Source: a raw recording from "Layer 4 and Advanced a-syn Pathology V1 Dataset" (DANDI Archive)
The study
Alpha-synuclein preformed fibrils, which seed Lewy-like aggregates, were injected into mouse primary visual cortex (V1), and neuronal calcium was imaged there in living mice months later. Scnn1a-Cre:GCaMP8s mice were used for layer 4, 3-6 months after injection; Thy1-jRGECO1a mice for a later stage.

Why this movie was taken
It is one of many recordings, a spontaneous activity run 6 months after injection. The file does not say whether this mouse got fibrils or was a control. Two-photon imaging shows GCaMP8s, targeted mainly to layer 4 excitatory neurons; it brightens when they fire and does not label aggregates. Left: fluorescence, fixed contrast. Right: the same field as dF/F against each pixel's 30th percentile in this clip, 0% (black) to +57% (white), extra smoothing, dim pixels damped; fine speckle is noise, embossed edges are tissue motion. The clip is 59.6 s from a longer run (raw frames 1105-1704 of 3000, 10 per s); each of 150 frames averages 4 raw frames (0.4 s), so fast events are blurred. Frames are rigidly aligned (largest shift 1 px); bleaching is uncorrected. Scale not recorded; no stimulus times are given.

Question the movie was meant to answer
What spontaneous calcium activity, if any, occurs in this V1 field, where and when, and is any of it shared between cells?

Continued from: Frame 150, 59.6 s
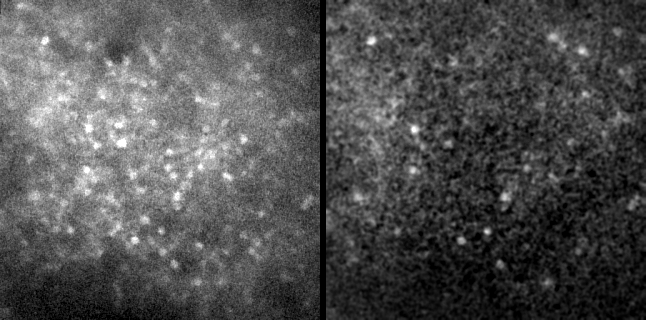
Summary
GCaMP8s reports spike-related calcium, here mainly in layer 4 excitatory neurons of V1. Two patterns coexist. In one, individual somata fire selectively. In the other, brightness over much of the field swings by about 10-20%, probably partly from many axons and dendrites sharing input.

Activity was sparse at 0 s. The first shared rise (about 4-13.6 s, breaking into pulses after 10 s) recruited roughly ten cells with staggered peaks, and a second (16-20 s) recruited a largely different set near the vessel and edges. Sparse firing and weaker rises followed until a two-pulse third event (32.8-34.8 s). Short rises led into the fourth (39.2-43.2 s), the strongest, which again recruited about ten neurons in turn. Shorter rises followed at 44.8-46.4 s, engaging a left-side group, and at 47.6-48.4 s. The rise at 50.8-52.4 s had few strong cells. After a rise at 54.4-54.8 s, a last one from 55.6 s lasted to the end. One lower neuron stayed raised from 54.4 s to the end.

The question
The movie answers partly. Spontaneous activity is clear: compact somata rise well above nearby tissue throughout the field, as at 0.0, 45.6 and 59.6 s. Near silence intervenes at 2.0, 15.2, 30.4 and 44.4 s, though weakly active cells are hidden when the whole field dips below baseline.

Some activity overlaps between cells, most clearly at 7.2-9.6, 16.4-19.6, 40.4-42.8 and 45.2-46.4 s. Membership and timing differ between events, and the number of active somata follows field brightness only loosely, so this is loose co-recruitment rather than strict synchrony.

The field-wide component is less certain. The pattern of inactive somata does not change at the sharpest falls (35.2, 46.8, 55.2 s), so there is little sign of tissue motion, and those falls are within the sensor's reach (half-decay near 0.2 s in fly neurons; PMC10060165). Blood-flow effects on two-photon signal in V1 averaged only about 1% at running onset (PMC12119086). However, the contrast of inactive-looking structure rises and falls almost in proportion with the field, and similar swings occur in four other recordings, one from this mouse and three from other mice. A common brightness change unrelated to calcium therefore cannot be excluded, although left-first or patchy spread (4.0, 54.0 s) argues against a purely uniform one. Connections between cells, sensory or arousal drive, and any effect of alpha-synuclein cannot be determined here.

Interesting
1. Somatic firing is partly uncoupled from the diffuse signal. The conspicuous soma brightened as that signal fell at 38.0 and 52.4 s, but not at 55.2 s. This could reflect delayed local excitation or separate input. Confidence in the uncoupling is moderate, but low in a fixed delay. Test it across all 3,000 frames at full rate, with neuropil subtraction and event-shuffled controls.

2. Two left-side neurons rose together at 42.8 and 45.2 s and held similar signals to 46.8 s, but only the nearer rebounded strongly at 48.0 s; it was active again at 59.6 s. They could share input yet differ in excitability. Confidence is low, with so few events. Test it with pairwise statistics over longer runs, then single-cell photostimulation or paired recording.

3. One lower neuron, only moderately active near 45 s, stayed raised for over 5 s through both a collapse and a new rise. This could mean sustained firing, or slow calcium clearance in a stressed cell. Confidence is high in the long signal but low in its cause. Test it with targeted electrophysiology, and compare such bouts in fibril-injected and control mice alongside aggregate labelling.

